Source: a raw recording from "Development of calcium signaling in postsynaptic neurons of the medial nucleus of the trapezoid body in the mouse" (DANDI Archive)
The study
The MNTB is an auditory brainstem relay of glycinergic neurons, each driven by a giant glutamatergic synapse, the calyx of Held. The authors image calcium in brainstem slices from mice aged one day to three weeks, spanning hearing onset at about day 12, while giving transmitter receptor agonists or trains of electrical stimuli.

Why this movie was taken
It is one of many recordings made to compare receptors and ages, not chosen for what it shows. Here NMDA, agonist of NMDA-type glutamate receptors, is applied to a slice from a female mouse at postnatal day 7. Widefield GCaMP fluorescence (brighter when calcium rises). Left: fluorescence, fixed contrast, not bleach-corrected. Right: dF/F against the first 40 s, smoothed; dark grey is no change, black -10.1%, white +30.3%. Its bleaching correction is rough (linear, by region, to the last 40 s), so slow or lasting changes may be distorted. Motion is uncorrected: paired light and dark edges suggest movement; bands or uniform shifts may be optical. 100 frames, every second raw frame, about 6 s apart, 0 to 594.9 s; pixels binned 4x4. Drug time and dose, and spatial scale, are not recorded. The picture may be rotated or mirrored.

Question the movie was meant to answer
Does fluorescence in MNTB cells change during a recording with NMDA application at this age and, if so, when, where and for how long?

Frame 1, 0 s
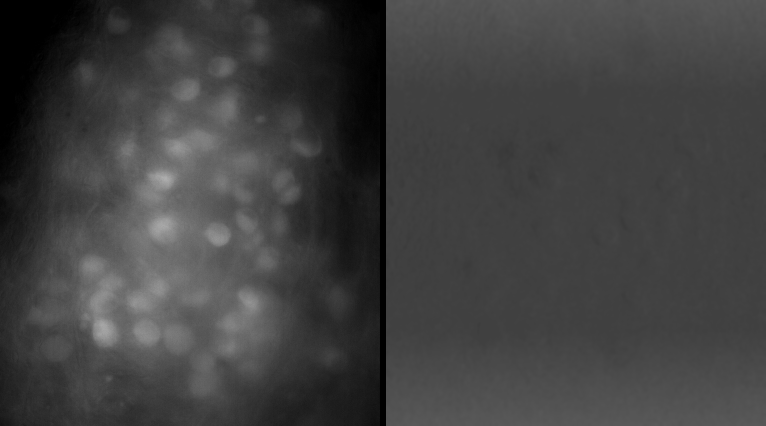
The MNTB principal neurons are at rest, with no calcium response yet: the round somata already glow with baseline GCaMP, but in dF/F almost no cell stands out from the tissue. The faint lighter bands along two edges cross cells and background alike, so they are probably optical. The neurons cluster in a dense group, and haze from out-of-focus cells and neuropil surrounds them. Several somata look crescent-shaped or unevenly bright, probably because GCaMP is largely kept out of the nucleus. Brightness differences between cells could reflect expression, depth or resting calcium.

From other work, each neuron is normally driven by one calyx of Held, which releases glutamate onto AMPA and NMDA receptors on the soma; the neuron then sends glycinergic inhibition to other auditory nuclei. At P7, before hearing onset, the calyx is still maturing and NMDA receptors are abundant, declining later.

Bath NMDA bypasses the calyx and tests those receptors. Opening them should admit calcium directly and, by depolarising the cell, through voltage-gated channels too, although magnesium block at resting potential may limit this. Pumps, exchangers and mitochondria would then clear the load. The drug time is unrecorded, so its arrival must be inferred from the cells.

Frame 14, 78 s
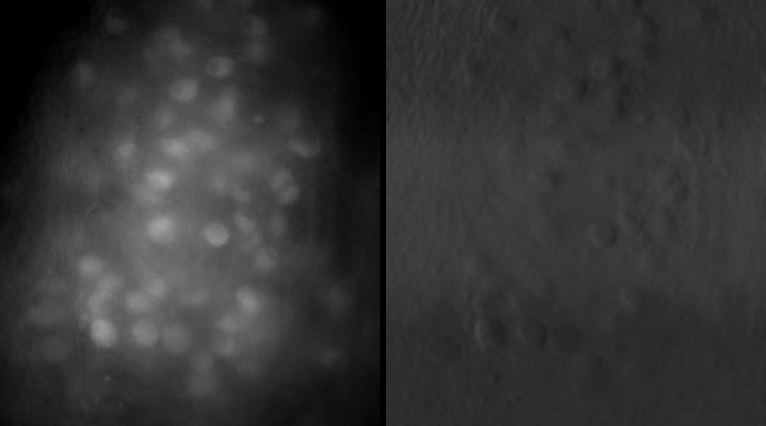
The MNTB neurons are still at rest: over these 78 s no soma brightens as a whole, so there is no sign yet of calcium entering through NMDA receptors. From about 36 s, somata gain a light rim on one side and a dark rim on the other, and these strengthen steadily. The rims face the same way in separate cells, and fine texture in the surrounding tissue shows similar relief, so the slice is drifting slightly rather than individual cells responding. It may be settling or shifting with the bath flow. The slight overall darkening and broad bands cross cells and background alike, which fits bleaching or uneven light better than falling calcium.

The quiet suggests that NMDA has not yet reached the cells at an effective level, or that magnesium is still blocking the receptors. The neurons also show no clear spontaneous calcium transients, perhaps because slicing removes the cochlear drive known to excite them before hearing, though brief events could fall between frames.

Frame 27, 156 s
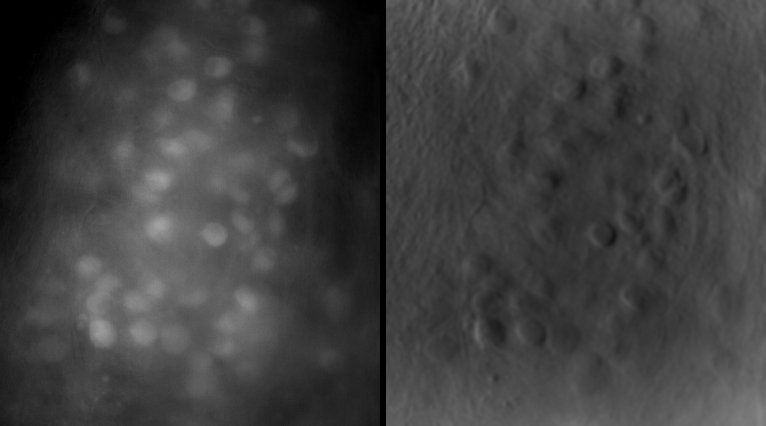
The MNTB neurons still show no clear NMDA response at 156 s: no soma brightens as a whole, so there is no calcium entry that can be assigned to a cell. The light and dark rims on opposite sides of the somata deepen as the slice keeps drifting, and the drift roughly doubles in speed after 144 s.

Several somata now look darker than the tissue around them. A real fall in resting calcium is possible, but bleaching of GCaMP-rich cells or loss of focus explains it more simply.

The tissue as a whole changes direction. The middle of the group, which the band flickers at 90, 120 and 144 s barely touch, had faded by nearly 2% by 144 s, probably through bleaching; by 156 s it has regained more than 1%. Neuropil and out-of-focus cells beginning to take up calcium would be one explanation. However, the change is smooth and strongest at the dim margins, so a small amount of added or scattered light could produce it. Together with the faster drift, it may mean that the bath has just changed. Only a rise that lasts and fills the somata would show that NMDA receptors have opened.

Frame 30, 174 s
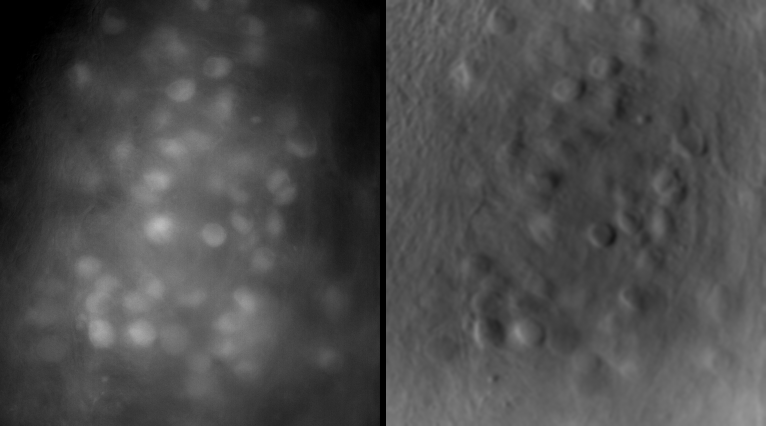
The first MNTB neurons now take up calcium, one after another. The soma at the lower end of the group, right-hand member of a bright pair, starts to brighten at 162 s and keeps rising through 174 s. By 174 s the brightest central soma, one at the edge of the group and a few others are filling too, along with blurred patches that are probably deeper cells. Whole somata brighten while close neighbours, including the other member of the pair, rise no more than the tissue around them, so drift or stray light cannot explain it. The tissue as a whole also climbs, by about 2% since 156 s.

This is probably NMDA reaching an effective level and opening receptors. The slow, staggered climb fits gradual drug arrival, with each cell responding according to its depth, receptor number and how far depolarisation has relieved magnesium block; in rat pups these postsynaptic receptors are blocked by magnesium at rest (PMC5541344). Voltage-gated channels may add calcium. Extra glutamate from the calyces is a less likely source, because NMDA reduces evoked release from the calyx in rat pups (PMC5541344). The cell-by-cell rise is still small and limited to a minority, so whether it spreads and lasts is open.

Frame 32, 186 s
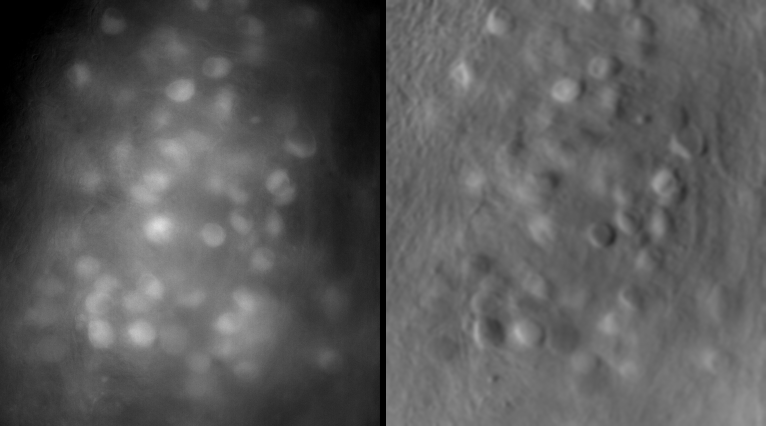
The NMDA response is spreading: more MNTB neurons are taking up calcium, while those that had already begun continue to fill. Between 174 and 186 s whole somata brighten near the upper end of the group and in the touching cluster at its edge, and blurred patches, probably deeper neurons, emerge around the centre. The first responder, in the lower pair, keeps loading, from about 6% to 11% above its starting fluorescence, so influx still exceeds clearance there.

New responders appear at scattered sites rather than along a moving front. That fits drug soaking through the slice and each cell crossing its own threshold as depolarisation relieves magnesium block, better than a wave passed from cell to cell. The other member of the lower pair and an isolated round soma near the centre brighten less than the tissue around them, perhaps because they have fewer available receptors or poorer health.

The tissue between somata rises too, by about 4% in the middle of the group in 12 s. Dendrites and out-of-focus neurons are probably loading, though scattered light from responding cells must add to it.

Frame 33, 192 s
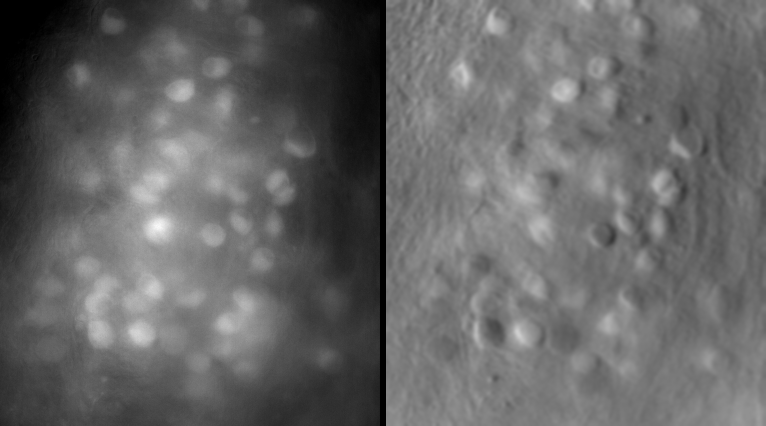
The NMDA response is now climbing fast across the whole group. Between 186 and 192 s the middle of the group gains about 3%, in somata and the tissue between them alike, and no part of the field dims. The brightest central soma, the blurred patch beside it, probably deeper neurons, and the bright soma near the upper end all gain about 5%, more than their surroundings. Calcium entry probably exceeds clearance in most recruited cells as NMDA keeps soaking in.

The tissue-wide gain differs from the earlier band flickers, which changed mainly the field margins and reversed within seconds. It is more likely calcium rising in neuropil and in the many neurons above and below focus, with some scattered light; a change in illumination cannot be fully excluded.

The first responder also keeps filling and gains on its surroundings. Its partner and the isolated round soma near the centre rise only with, or less than, the tissue around them, so a cell-specific response sits on top of the shared one. No wave crosses the group.

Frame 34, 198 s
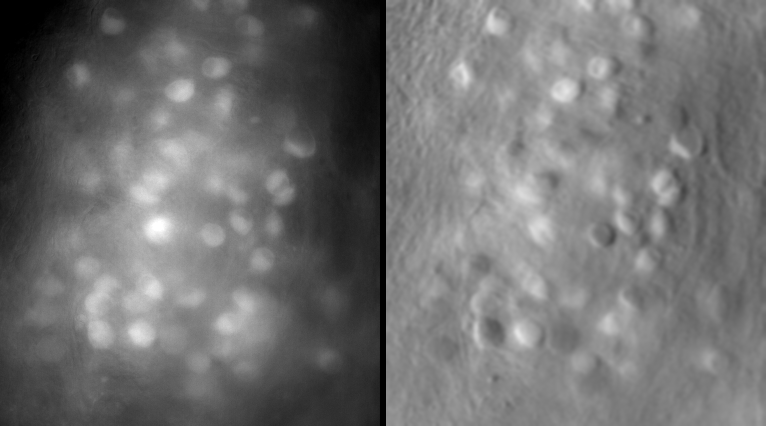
The NMDA response is near its steepest. Between 192 and 198 s fluorescence rises by about 3% across the middle of the group, and nearly every responding soma rises with it. The round neighbour in the upper pair gains most against its surroundings, so it is being recruited now, after its brighter partner. The soma just below the cluster at the group's edge also fills clearly across its body, another later responder probably crossing its threshold. The first responder, the central soma and the bright upper soma still gain a little on the tissue around them.

The tissue between cells climbs almost as fast as the cells, so much of each gain is shared. Loading of dendrites and out-of-focus neurons is the likeliest source. The isolated round soma near the centre and the dark lower partner lighten only about as much as their surroundings, so they still show no response of their own.

The climb over tens of seconds, without brief spikes at this sampling, suits sustained receptor activation by bath drug better than bursts of synaptic input. No recovery has begun.

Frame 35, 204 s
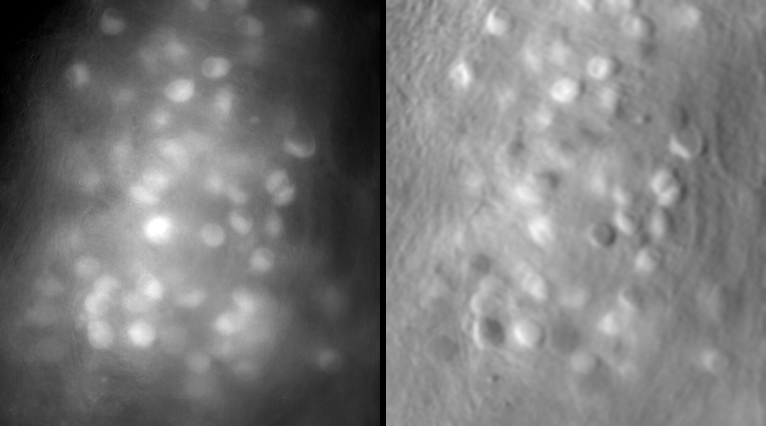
The MNTB neurons and the tissue around them are still loading calcium: the middle of the group gains another 2% between 198 and 204 s. The clearest cell-specific gain is in the round neighbour of the upper pair, which is still pulling ahead of its surroundings; the soma below the edge cluster does so too. Entry through NMDA receptors, probably with some through voltage-gated channels, therefore still exceeds pumping and buffering in these later responders.

The central soma and the bright upper soma continue to brighten, but now no faster than the tissue, so their own lead has stopped growing. Either their influx is nearing balance with clearance, or out-of-focus cells are catching up and filling in the haze around them. The first responder still rises and keeps its lead.

The isolated round soma near the centre and its dark counterpart in the lower pair still rise less than their surroundings. Neighbours sharing the same bath thus differ, pointing to differences in receptors, health or local drug access. No new cell clearly joins, and none recovers.

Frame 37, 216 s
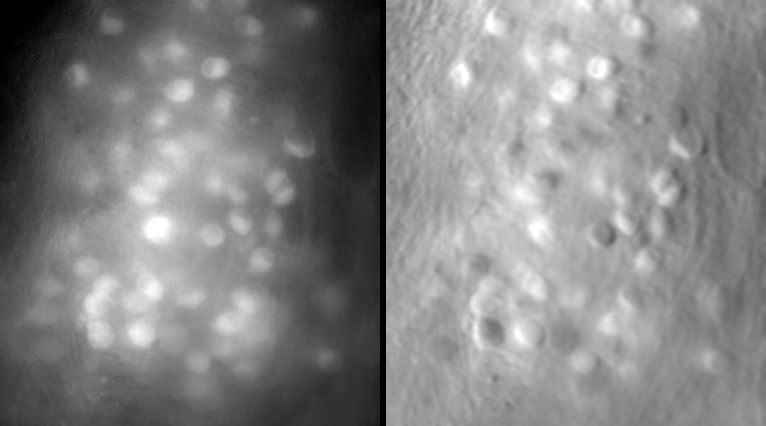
The NMDA response is approaching its peak. Between 204 and 216 s the middle of the group gains a further 2%, to about 16% above its starting level, but the rate is falling. The round neighbour in the upper pair keeps filling ahead of its surroundings, around a slightly dimmer centre, probably the GCaMP-poor nucleus, and reaches about 26%. An angular soma at the group's outer edge near the upper end also gains. These cells are probably still admitting calcium faster than they can clear it.

Elsewhere the somata flatten while the tissue between them keeps rising. The first responder, the central soma and the bright upper soma barely gain, so each loses some of its lead over the surroundings. Influx and clearance in these cells may be near balance, or receptors may be starting to desensitise; continued loading of neuropil and out-of-focus neurons would give the same picture. The isolated round soma and the dark lower partner still lag behind the tissue around them. Later loading of the round upper neuron beside an earlier one argues for cell-to-cell differences rather than slow drug access to that end alone.

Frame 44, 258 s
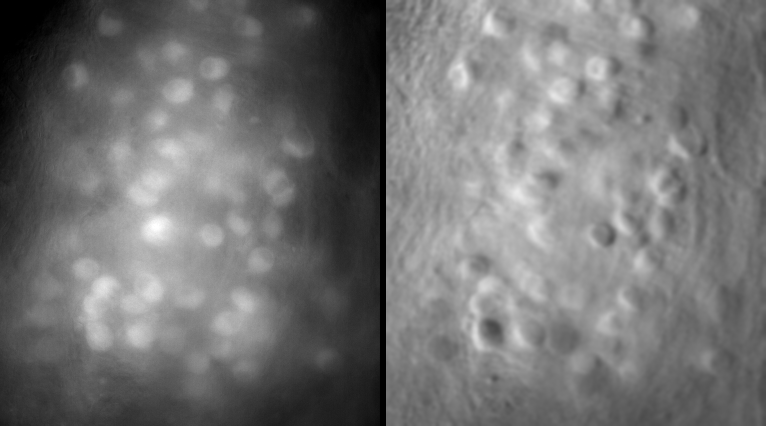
The NMDA response peaks and begins to subside. The tissue as a whole is highest at about 222 s, roughly 18% above its level just before the rise, stays nearly level to about 234 s, and has lost only a small part by 258 s. The cell-specific part falls much faster: by 258 s the first responder, the touching cluster at the edge, the soma below it and the bright upper soma have lost about two thirds or more of their lead over their surroundings. The central soma, the round upper neighbour and the angular soma at the outer edge still keep over half of theirs. In the first group, clearance has probably overtaken entry, although drift and defocus also blur these somata.

The margins of the field darken abruptly at 258 s while the middle hardly steps, so that part is optical.

The decline fits drug washout, or receptor desensitisation or calcium-dependent inactivation, with pumps, exchangers and mitochondria removing the load. Without the drug timing these cannot be separated. The slower tissue-wide signal may reflect slower washout or clearance in deep cells and neuropil. The isolated round soma and dark lower partner never showed a rise of their own.

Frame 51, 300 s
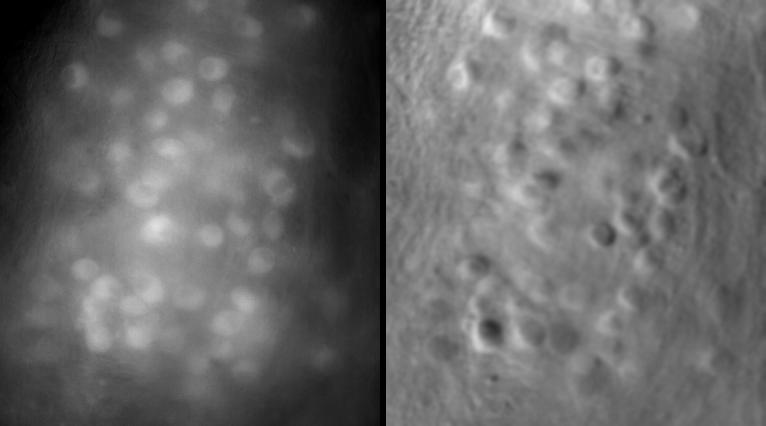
Recovery continues, but at two speeds. Between 258 and 300 s the cell-specific calcium signal nearly disappears in many recruited MNTB neurons: the edge cluster and the soma below it no longer exceed their surroundings by more than they did at rest, and the first responder and bright upper soma keep less than a fifth of their gain. The round upper neighbour, the central soma and especially the angular soma at the outer edge keep more. The central soma is reduced largely to a light crescent, which drift could exaggerate. Pumps, exchangers and mitochondria are probably removing calcium faster than it enters, as NMDA washes out or its receptors desensitise.

The tissue as a whole is far from recovered: the middle of the group still stands about 9% above its starting level, some 60% of its peak rise. Calcium therefore probably remains raised in neuropil and out-of-focus neurons, and the in-focus somata may share it.

Part of the fall at 300 s comes as one step across the field and may be optical. Darkening of the isolated round soma and the dark lower partner relative to their surroundings need not mean calcium below rest. No cell is newly recruited.

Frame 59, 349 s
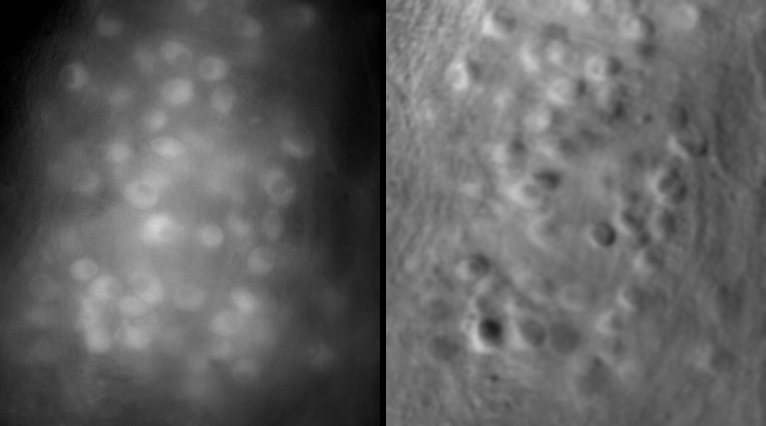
The slice is in a slow recovery, with the shared calcium signal still well above rest and no new cell recruited. Between 300 and 349 s the middle of the group falls only from about 9% to 8% above its starting level, so more than half of the tissue-wide rise is still present. Clearance in neuropil and out-of-focus neurons is probably slow, or NMDA is still leaving the tissue.

Little remains of the cell-specific response. The ring of the round upper neuron fades further, and the central soma loses more of its lead. The angular soma at the outer edge hardly changes and still stands out, so the lasting cells are scattered rather than confined to one end; drift prevents a firm end time for any of them. Neither the first responder nor the central soma refills, so there is no second wave of entry.

Several blurred, probably deeper, somata near the lower end remain darker than their surroundings across the whole cell body, without the paired rims of drift. Calcium falling below its starting level is possible, but bleaching of GCaMP-rich cells, loss of focus, or simply a smaller response than the tissue around them is at least as likely.

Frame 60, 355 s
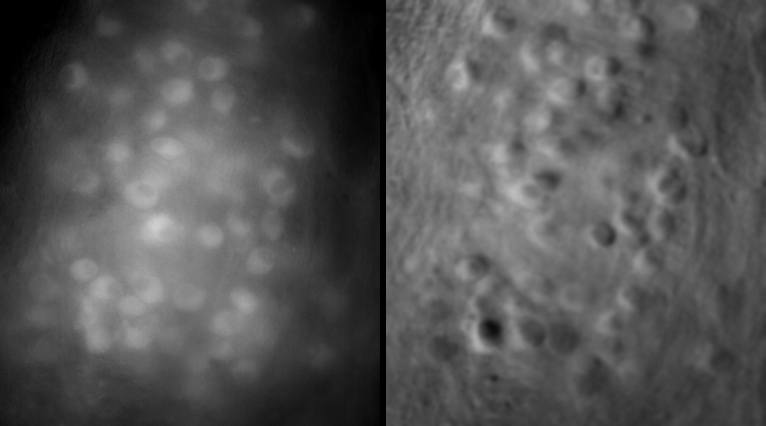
The MNTB neurons show no new calcium event in these 6 s, and the slow tissue-wide recovery is not measurably advanced. Both the upper and lower margins of the field darken by about 5% in dF/F, while the middle changes by only about half a percent. Somata, neuropil and cell-free tissue dim together in a smooth gradient: the upper pair, the dark lower partner, the first responder and the blurred, probably deeper, somata nearby keep almost the same contrast against their surroundings. Pumps and exchangers would lower calcium cell by cell, so this shared step is more likely optical, like the earlier band flickers, than a burst of clearance.

The central soma and the isolated round soma, in the steady middle, barely change, and no cell refills, so there is no sign of renewed entry through NMDA receptors. The isolated round soma keeps its one-sided dark rim, which still fits slice drift rather than a calcium change.

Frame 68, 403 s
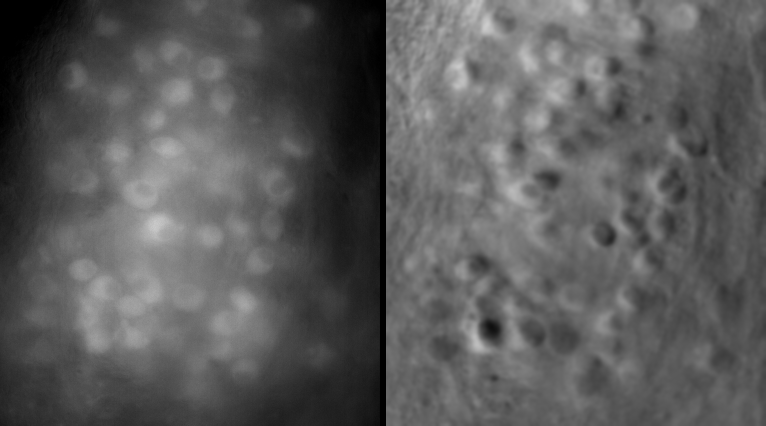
The shared calcium signal keeps declining slowly, and no soma refills or is newly recruited. The dimming of both field margins at 355 s has already reversed by 361 s, in cells and surrounding tissue together, which supports reading it as optical. In the steady middle of the group the tissue then falls from about 7.5% to 6.3% above its starting level by 403 s, so a little under half of its peak rise remains. This is faster than the fade seen before the response, so calcium leaving neuropil and out-of-focus neurons probably contributes along with bleaching.

The isolated round soma now looks dark across its whole body, not only at one rim, so drift alone no longer explains it. Like the dark lower partner and the blurred cells beside it, it stays below surroundings that are themselves still raised. A smaller response than the tissue around it, bleaching or loss of focus remains likelier than calcium held below rest.

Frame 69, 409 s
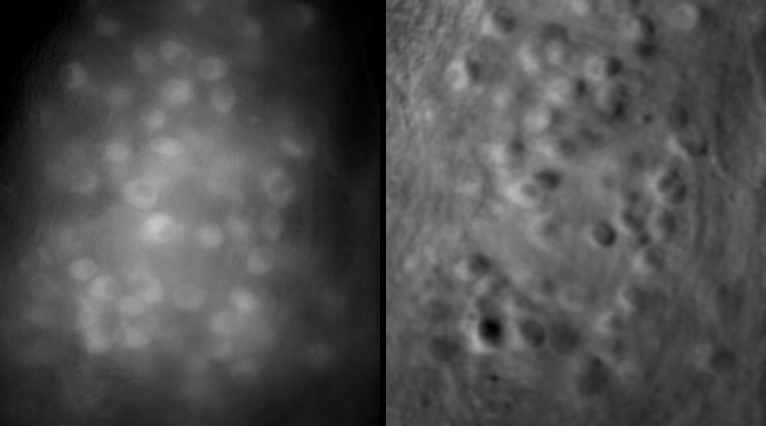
The MNTB neurons show no calcium event in any individual cell over these 6 s. The upper and lower margins of the field dim by about 5% in dF/F, but the upper pair, the dark lower partner with its bright-rimmed surroundings, the blurred and probably deeper somata beside it and the cell-poor tissue all darken with their neighbours. Each soma keeps nearly the same contrast. Clearance by pumps and exchangers would differ from cell to cell and follow cell outlines, so this shared step is most likely optical, like the one at 355 s that reversed within 6 s.

The middle of the group, including the central soma and the isolated round soma, barely changes, and no neuron refills, so there is no sign of renewed receptor opening. The tissue there remains about 6% above its starting level, and its slow decline is too small to follow over 6 s.

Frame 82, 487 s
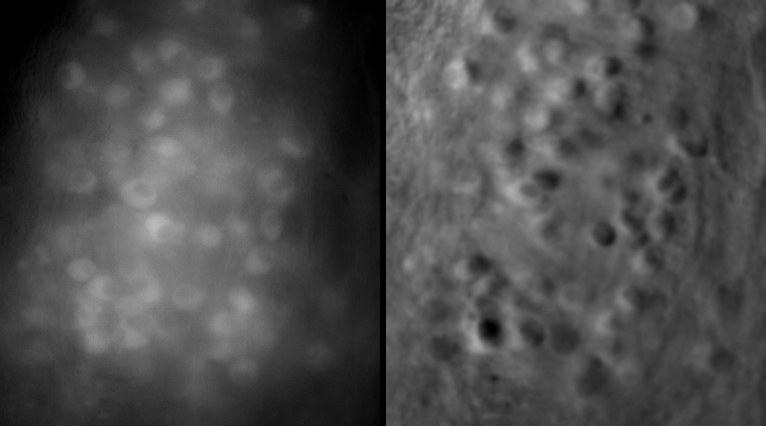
The slice continues its slow return toward its starting fluorescence: over these 78 s the middle of the group falls from about 6% to 4% above it, with no soma refilling and none newly recruited. The NMDA response has therefore not restarted. The fall is still faster than the fade before the response, so some calcium clearance probably continues, though bleaching takes a growing share. The first responder, its dark partner and the isolated round soma hold nearly the same contrast, and the upper pair falls along with the tissue around it.

One soma in the upper middle of the group is an exception: over the whole interval it loses its light side and darkens steadily, becoming a more evenly dark patch, and its outline in the fluorescence image becomes fainter. Calcium leaving this cell is possible, but the gradual change and blurred outline point more toward it slipping out of focus as the slice drifts. Loss of GCaMP from a damaged cell cannot be excluded.

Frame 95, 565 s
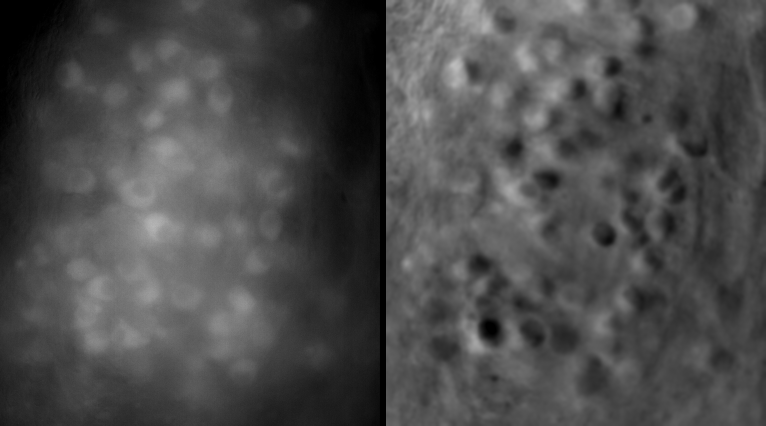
The MNTB neurons stay quiet for these 78 s: no soma refills and none is newly recruited. The middle of the group falls by only about 1%, to 3% above its starting level, which is no faster than the fade before NMDA acted, so bleaching alone could now account for it and any further clearance cannot be seen. Both field margins dim at 553 s and lighten again by 559 s, but somata and the tissue between them shift together, so this is another optical fluctuation rather than calcium leaving and re-entering cells.

The dark lower partner, the isolated round soma and the blurred, probably deeper, cells hold nearly the same contrast against their surroundings. This steadiness suits lasting bleaching or displacement better than active calcium regulation, though damaged cells losing GCaMP remain possible.

Whether calcium has fully returned to rest is uncertain. The tissue is still brighter than at the start despite bleaching along the way, so a modest rise may persist. The single rise that began at about 150-162 s and has been declining since about 222-234 s remains the only clear response.

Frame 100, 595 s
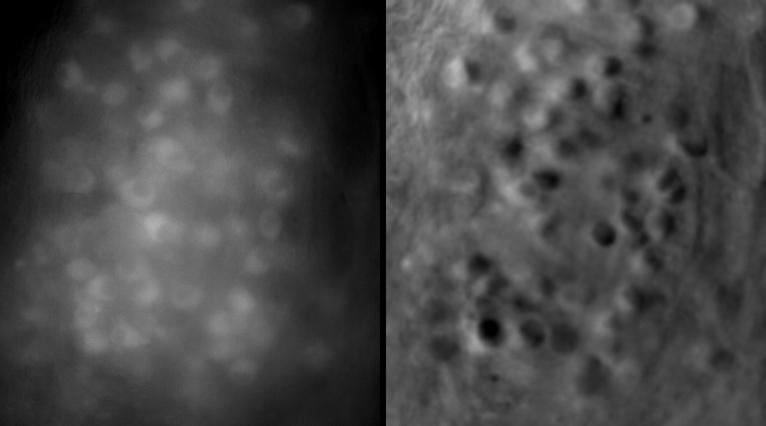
The MNTB neurons end the recording quiet: over these last 30 s no soma fills with calcium and none is newly recruited. Both field margins dim at 577 s and lighten by 583 s, with somata and the tissue between them changing together, so this is another optical flicker. The dark lower partner and the isolated round soma keep their contrast while the slice goes on drifting slowly.

Across the recording, the neurons made one response in two parts. A subset of in-focus somata filled one after another from about 162 s, and most lost their own signal by about 300 s, with scattered cells lasting longer. Beneath them, fluorescence of the whole tissue rose by about 18%, peaked near 222 s, and was still more than half raised at 349 s. This fits NMDA receptors opening and clearance then overtaking entry, although without the drug time or a receptor blocker that remains an inference. Cells that never filled by themselves may lack available receptors, be unhealthy, or have small responses hidden by the shared signal. The tissue ends about 2% above its start; as bleaching must have lowered it meanwhile, full return of calcium to rest is not shown.

